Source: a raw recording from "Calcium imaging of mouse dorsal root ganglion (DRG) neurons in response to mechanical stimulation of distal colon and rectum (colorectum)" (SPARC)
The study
The authors image whole DRGs ex vivo, still connected to the colorectum, to characterise how colorectal sensory neurons respond to mechanical and chemical stimuli and in which ganglia they lie. VGLUT2 sensory neurons express the calcium sensor GCaMP6f (brighter when calcium rises).

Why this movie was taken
It is one of many recordings across ganglia, mice and stimuli, not selected for what it shows. It is widefield imaging of the L1 DRG of a female, 21.7 weeks, zymosan group. The file name indicates mucosal shear (fluid flow along the colorectal lining); onset times are not recorded. Only a small share of a ganglion's neurons serve the colon. Top: fluorescence as deposited, reduced in size. Bottom: same field, aligned, showing each spot's rise over baseline relative to its surroundings (black none, white 4%), lightly smoothed in space and time; it hides field-wide changes, and focus shifts, movement or debris can light it up. Rings or crescents there when tissue shifts are probably dust. 175 frames, 0 to 34.8 s, one in 12 of 2100 kept, so brief events can be missed. Scale not recorded; the record's pixel size and frame rate do not fit this file.

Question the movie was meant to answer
Do any neurons in this ganglion change calcium during the shear recording, and if so which, when and for how long?

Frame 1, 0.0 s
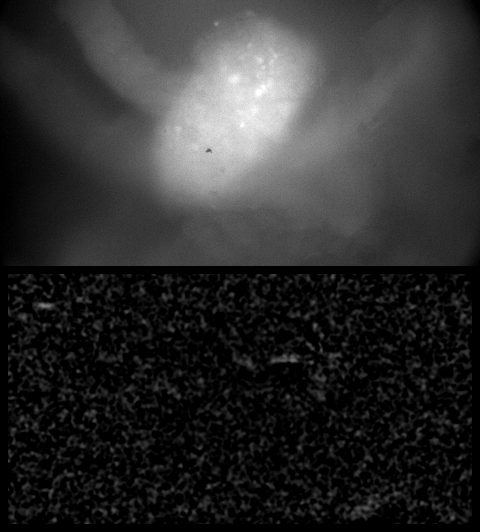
The L1 dorsal root ganglion is at rest or close to it, with no neuron clearly responding yet. The ganglion is the bright oval body, and the paler bands running into it are probably its roots and nerve. It houses the cell bodies of sensory neurons, each with one branch to the periphery and one to the spinal cord. From other work, colonic afferents reach thoracolumbar ganglia such as L1 through the lumbar splanchnic nerves (PMC6288476). Fluid shear along the mucosa should deform their endings and open mechanosensitive channels. Spikes reaching the soma would then admit calcium through voltage-gated channels, and GCaMP6f would brighten quickly and return to baseline within 1 to 2 s of a spike, summing when spikes come faster (PMC6513768). Zymosan is used to induce colorectal hypersensitivity, but one recording cannot show that effect.

A cluster of small, rounded somata stands out from the diffuse glow of deeper and out-of-focus VGLUT2 neurons. Their steady brightness may reflect more sensor, higher resting calcium, poor health or simply better focus, so it does not mark them as colonic. The change map shows no convincing soma-shaped rise: its faint streaks are elongated, and one lies outside the ganglion, which suggests surface structures or debris rather than firing.

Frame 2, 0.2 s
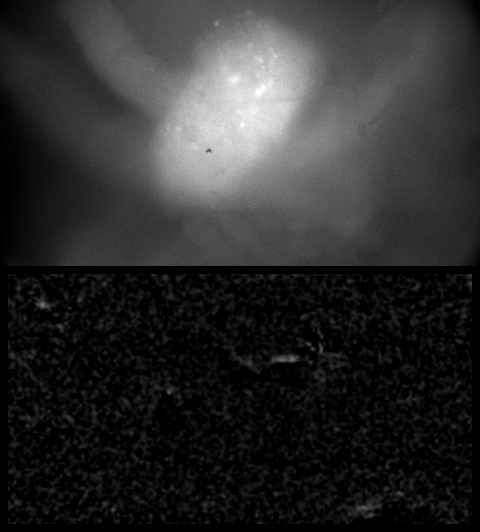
The ganglion still shows no neuron that is convincingly responding. Over 0.2 s, GCaMP6f could begin to rise after a burst of spikes, but the bright somata keep their brightness and no rounded, cell-sized rise appears among them.

The strongest change is the streak beside the bright cluster, which stays in place at about the same strength, with a darkened strip along one side and thin branching lines near the adjacent ganglion margin. Paired bright and dark edges and branching lines suggest a capsule fold, small vessel or surface fibre lying slightly off its average position, rather than a sensory soma admitting calcium. Nothing here shows it moving at this moment.

One small spot now stands out at the opposite margin of the ganglion. It could be the start of a response in a single neuron, but it borders a darkened patch and lies close to a tiny dark speck, so a displaced edge or speck is more likely. A neuron's signal should hold its position and then decay as calcium is cleared. Whether shear has begun is unknown.

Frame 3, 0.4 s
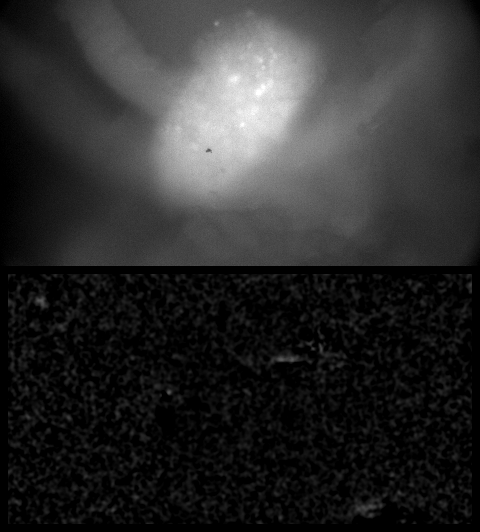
The ganglion still shows no convincing calcium response, and the bright clustered somata keep their steady fluorescence with no cell-sized rise. If any colonic afferents have begun to fire, too little calcium has reached their somata to stand out here.

The small spot at the ganglion margin holds its position but does not grow, and the darkened patch beside it also persists. Holding still for 0.2 s fits a neuron with slightly raised calcium, but also an edge displaced from its average position, which I still favour.

The streak beside the cluster and the patch outside the ganglion keep their places, and their small changes in outline are no larger than the background flicker. The tissue is therefore effectively still, so neither structure is evidence of a stimulus reaching the preparation.

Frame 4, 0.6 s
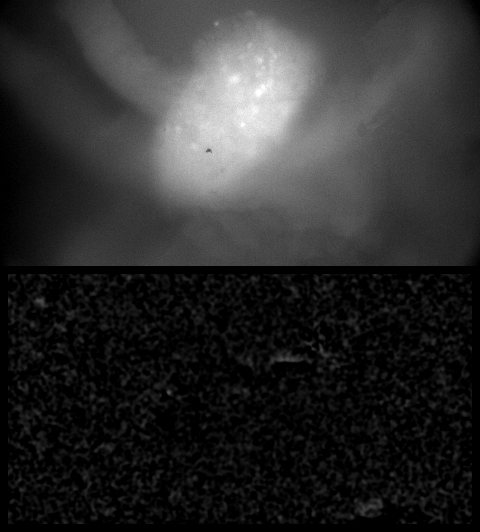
The ganglion still shows no neuron with a convincing calcium rise. The clustered somata hold their fluorescence, so any afferent firing so far has not brought in enough calcium to register.

The small spot at the ganglion margin stays in place without growing, and a tiny dark speck lies close to it in the fluorescence image. A bright point paired with a dark one fits a speck or tissue edge sitting slightly off its average position better than a soma filling with calcium. A weakly active neuron underneath is not excluded.

The streak beside the cluster keeps its shape and its dark border, and the surface detail is as sharp as before. Neither movement nor a focus change is therefore masking or imitating a response at this point.

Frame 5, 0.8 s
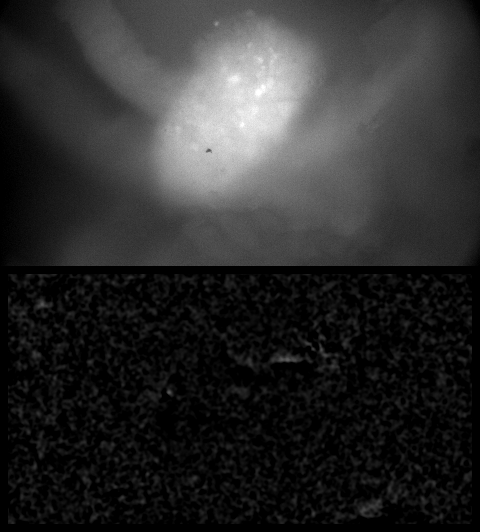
The ganglion remains without a convincing calcium response. The clustered somata keep their fluorescence, and the very faint, broad patch near a bright soma just below the cluster is no stronger than the surrounding flicker, so it is not evidence of firing.

The small spot at the ganglion margin has now lasted about 0.6 s at nearly the same strength, still with its dark partner alongside. A neuron firing one brief burst would probably have begun to dim as calcium was pumped out, although temporal smoothing blurs this and sustained firing could hold a plateau. The steady bright and dark pair still fits a displaced speck or edge better.

The streak beside the cluster lies close to a thin dark line crossing the ganglion surface, which supports a vessel, fibre or capsule fold rather than a soma. Like the patch outside the ganglion, it is effectively still. If shear has started, no afferent here shows it yet.

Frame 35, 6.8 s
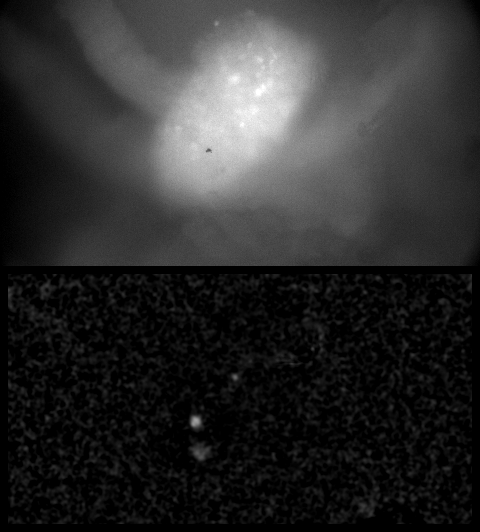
Three neurons now probably have raised calcium, the first convincing responses in this ganglion. A compact soma beside the dark speck, a broader one beyond it toward the ganglion end away from the bright cluster, and a small weaker one near the middle all begin to brighten between about 5.4 and 5.8 s. The tissue, still until then, starts to shake at about 5.5 s: the streak by the cluster begins to flicker and the small margin spot disappears, as a displaced edge would. Nearly simultaneous onset of jitter and calcium suggests that the stimulus began about then and recruited these afferents within a few tenths of a second, though no record of the onset confirms it.

Movement alone explains the rises poorly. The broad and central somata peak at about 6.2 s, near 2 to 3% above baseline, and then weaken, while the compact soma keeps climbing to nearly 4%. Separate firing and calcium clearance fit this better than a shared shift. The central one lies nearest the moving structures and is the least secure. The broad, soft spot is probably a deeper, out-of-focus soma.

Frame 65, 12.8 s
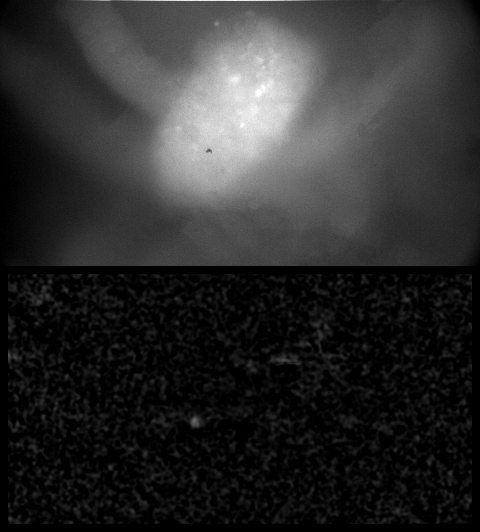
The first responders fire repeatedly and a fourth neuron joins them. The compact soma near the dark speck peaks at about 7.6 s, sinks by 11 s, rises again to a second, smaller peak at 12.2 s and is declining at 12.8 s. The broad, probably deeper soma recovers by about 8.5 s, fires again with a peak near 11 s and is back at baseline by 12.8 s. GCaMP6f should return to baseline within 1 to 2 s of the last spike (PMC6513768), so these second rises mean renewed firing rather than slow clearance.

The small central soma fades gradually, with superimposed wobble, and is gone by about 10.6 s. From about 8.4 s a separate small soma just beside it, on the side away from the bright cluster, produces three brief transients, near 8.8, 9.8 and 10.8 s, then falls silent.

The tissue keeps shaking throughout: at 12.4 to 12.6 s a nerve or root band and the streaks by the cluster light up and then fade. The compact soma neither flares nor vanishes with them, which supports real calcium. Continuing mechanical drive with intermittent firing would fit, but so would spontaneous bursting.

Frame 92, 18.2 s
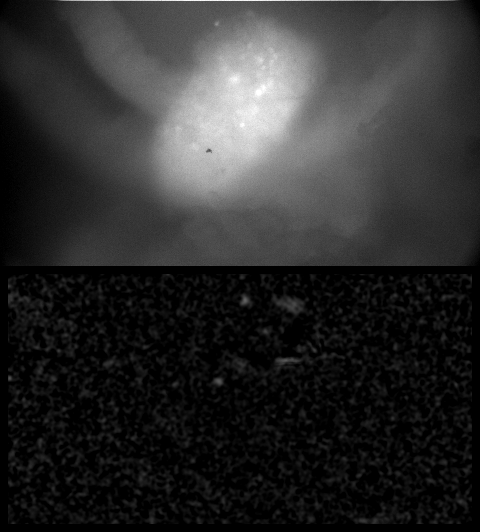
Activity passes from the compact soma near the dark speck to other neurons. That soma decays to near baseline by about 15 s. A small soma at the ganglion end nearest the bright cluster starts at about 13.2 s and climbs to its peak at 14.0 s, more than 6% above baseline. It partly recovers by about 16.2 s, rises again to a smaller peak near 17 s and is declining at 18.2 s. Two peaks with incomplete recovery suggest two bursts of firing in the same neuron.

The small mid-ganglion soma on the side away from the cluster fires brief transients again, near 13.8, 14.8 and 18.2 s, and the small soma beside it is weakly raised from about 15 to 18 s. A broad patch at the end nearest the cluster is raised from about 14.4 s and remains so at 18.2 s, persisting between flares of the nerve band and the crescent near the bright somata. It is probably a deeper active soma, though darkened tissue beside it leaves a surface shift possible.

Staggered responses during continued tissue shaking could reflect endings with different thresholds or adaptation, or spontaneous firing.

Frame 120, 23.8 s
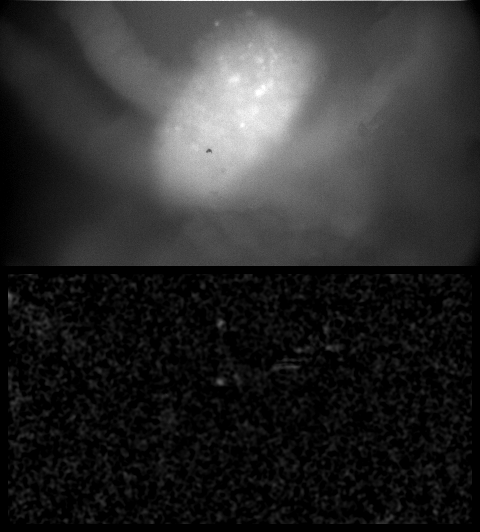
Earlier responses end, and small neurons begin taking on calcium again. The soma at the ganglion end nearest the cluster reaches baseline at about 20 s, and the broad patch beside it fades at about the same time. A fixed patch that rises and decays over seconds, out of step with the rapid shaking, fits a deeper active soma better than a shifted surface.

The mid-ganglion soma that fires brief transients does so once more near 20.4 s, is silent from about 22 s to 23.4 s and then brightens again by 23.8 s, so it is bursting repeatedly with irregular gaps of a second to a few seconds. Its small neighbour nearer the cluster also starts to rise at about 23.6 s, less securely because it borders moving structures.

A compact soma at the ganglion's flank, facing the nerve band, creeps upward from about 19 s and climbs faster after 23.4 s. Movement explains this poorly: the branching streaks look similar at 23.0 and 23.8 s, and the crescent fades after 23.6 s while the flank and mid-ganglion somata brighten. Repeated, unsynchronised bursts fit either intermittent drive from shear or spontaneous firing.

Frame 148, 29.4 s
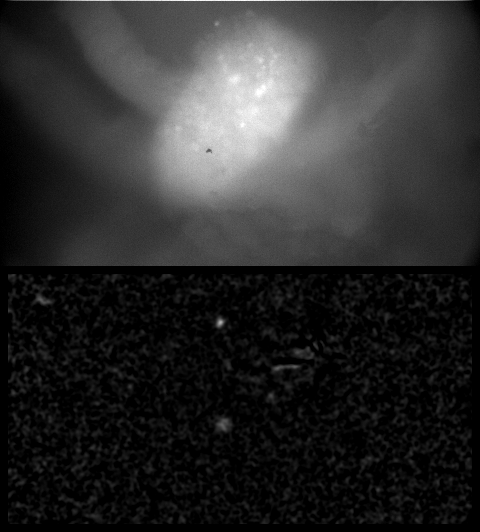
The set of active neurons changes as the shaking stops. The flank neuron facing the nerve band climbs to about 26 s and then holds near 3% above baseline through 29.4 s, so it is probably firing steadily or repeatedly. The bursting mid-ganglion soma peaks at about 24.4 s and is back at baseline by about 26 s; its small neighbour nearer the cluster follows and is quiet by 28 s.

Two other neurons join. A broad, soft soma beside the dark speck, on the opposite side from the compact one, rises from about 25.2 s to a plateau. Its position differs from both somata active at 6.8 s, so it is another cell. A small soma in the middle of the ganglion, below the streak by the cluster, rises from about 25.8 s and fluctuates, still faintly raised at 29.4 s.

The tissue settles by about 27.5 s, leaving a steady streak in a slightly new position. The flank neuron, the broad soma and the later mid-ganglion soma stay raised without it, which argues against jitter as their cause. If the shaking marks flow, firing outlasts it; spontaneous activity remains possible.

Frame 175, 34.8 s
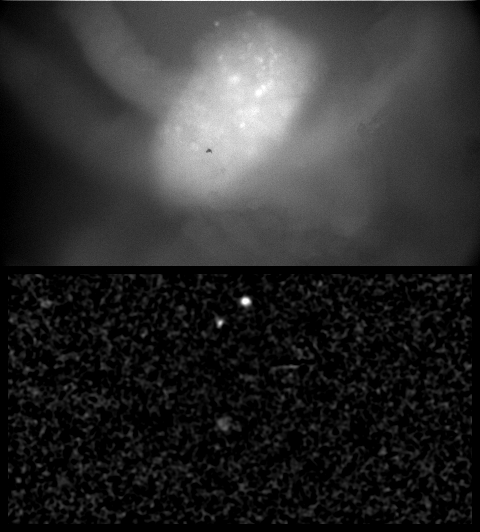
A small neuron at the ganglion end nearest the bright cluster has taken on the strongest calcium rise yet, and the recording ends with it still active. It starts at about 30.6 s, reaches a first plateau by 32.4 s, dips slightly near 33.5 s and ends about 7% above baseline, discernible in the fluorescence itself. It occupies the same position as the soma active from about 13 to 20 s, so this is very probably the same cell firing again. Its rise reaches the map's ceiling, so small changes in its firing could be hidden.

The flank neuron strengthens a little further, and the broad soma beside the dark speck stays raised. The small mid-ganglion soma below the streak peaks at about 29.8 and 31.0 s and returns to baseline by about 33 s. Such lasting signals suggest continued or repeated firing, though slow focus drift could contribute to the softer one. The tissue is steady throughout, so jitter cannot explain these rises.

Several neurons therefore probably responded, asynchronously, some in brief repeated transients and others for several seconds. If the earlier shaking marked shear, this last activity falls after it and could be after-discharge or spontaneous firing.

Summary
Sensory neurons in this L1 ganglion showed staggered, often repeated calcium rises rather than one shared response. If colorectal endings are deformed, their spikes can travel to the soma, admit calcium and brighten GCaMP6f. Nothing convincing changed until about 5.4 s. Between 5.4 and 5.8 s three somata began to brighten just as the tissue started to shake, and the shaking lasted until about 27.5 s.

The compact soma beside the dark speck peaked at 7.6 s and again at 12.2 s; the broad, probably deeper one peaked at 6.2 and 11 s. A small mid-ganglion soma fired brief transients from about 8.4 to 25 s. The neuron at the ganglion end nearest the bright cluster rose at about 13 s, peaked near 14 and 17 s, faded by about 20 s and rose again from 30.6 s to the end. The flank neuron ramped up mainly after 23 s and stayed raised. A broad soma on the other side of the speck stayed raised from about 25 s; it is a different cell from the earlier broad one.

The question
Partly answered. Yes, calcium very probably changed in about eight neurons, and probably in a ninth, deeper one near the cluster (about 14 to 19 s). Peaks were roughly 2 to 7% above baseline.

Compact soma by the speck: 5.4 to 14.5 s. Broad deeper soma: 5.6 to 7.6 and 10.2 to 12.2 s. Small central soma nearer the cluster: 5.4 to 10.4, 15 to 18 and 23.6 to 27.4 s, the least secure because it lies beside moving structures. Bursting mid-ganglion soma: 8.4 to 11.4, 13.6 to 15.4, 18 to 19, 20 to 21 and 23.6 to 25.2 s. End neuron: 13.2 to 19.5 s and 30.6 s to the end. Flank neuron: weakly from about 19 s, clearly from 23.4 s to the end. Late broad soma: 25.2 s to the end. Second mid-ganglion soma: 25.8 to 31.6 s.

Shear is not proven as the cause. The onset is unrecorded, and in the distension recording of this same field the bursting soma and the deep soma near the cluster were already active before about 5 s, when the tissue was still. Those two at least can probably fire spontaneously. Nothing shows that the cells are colonic.

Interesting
1. The shaking may reveal the shear period. It begins at about 5.5 s and ends at about 27.5 s, recurs at about 1.4 per second as sampled, and has closely similar timing in the second shear recording of this ganglion, but no comparable jitter appears in its two distension recordings. Pulsatile flow tugging the attached tissue would explain it. I am fairly confident that it marks flow, less so of the rhythm, since frame skipping can distort it; a saline-group shear recording from another mouse showed no such shaking. A pump log and full-rate frames would test this.

2. If so, three somata responded at flow onset, while the flank, late broad and end neurons were most active near or after its end. Mucosal afferents are described as silent at rest and firing a brief burst to light stroking (PMC6288476). The compact soma fits best: it was silent before onset and showed no rise in the distension recording of the same field. It also showed none in the second shear recording, perhaps because that was taken at another depth, so this is a candidate, not a classification. The broad deeper soma also rose soon after about 5.5 s in both distension recordings, so it may respond to stretch too. Repeated timed trials with no-flow controls and nerve block would test both.

3. The steadily brightest clustered somata showed no lasting rise beyond about 1%, while dimmer somata responded. Bright cells may have high resting calcium, poor health, more sensor or simply no colonic input. Confidence is low, because a bright baseline shrinks relative changes. Colonic retrograde tracing, a viability dye and a final depolarising potassium challenge would separate these.

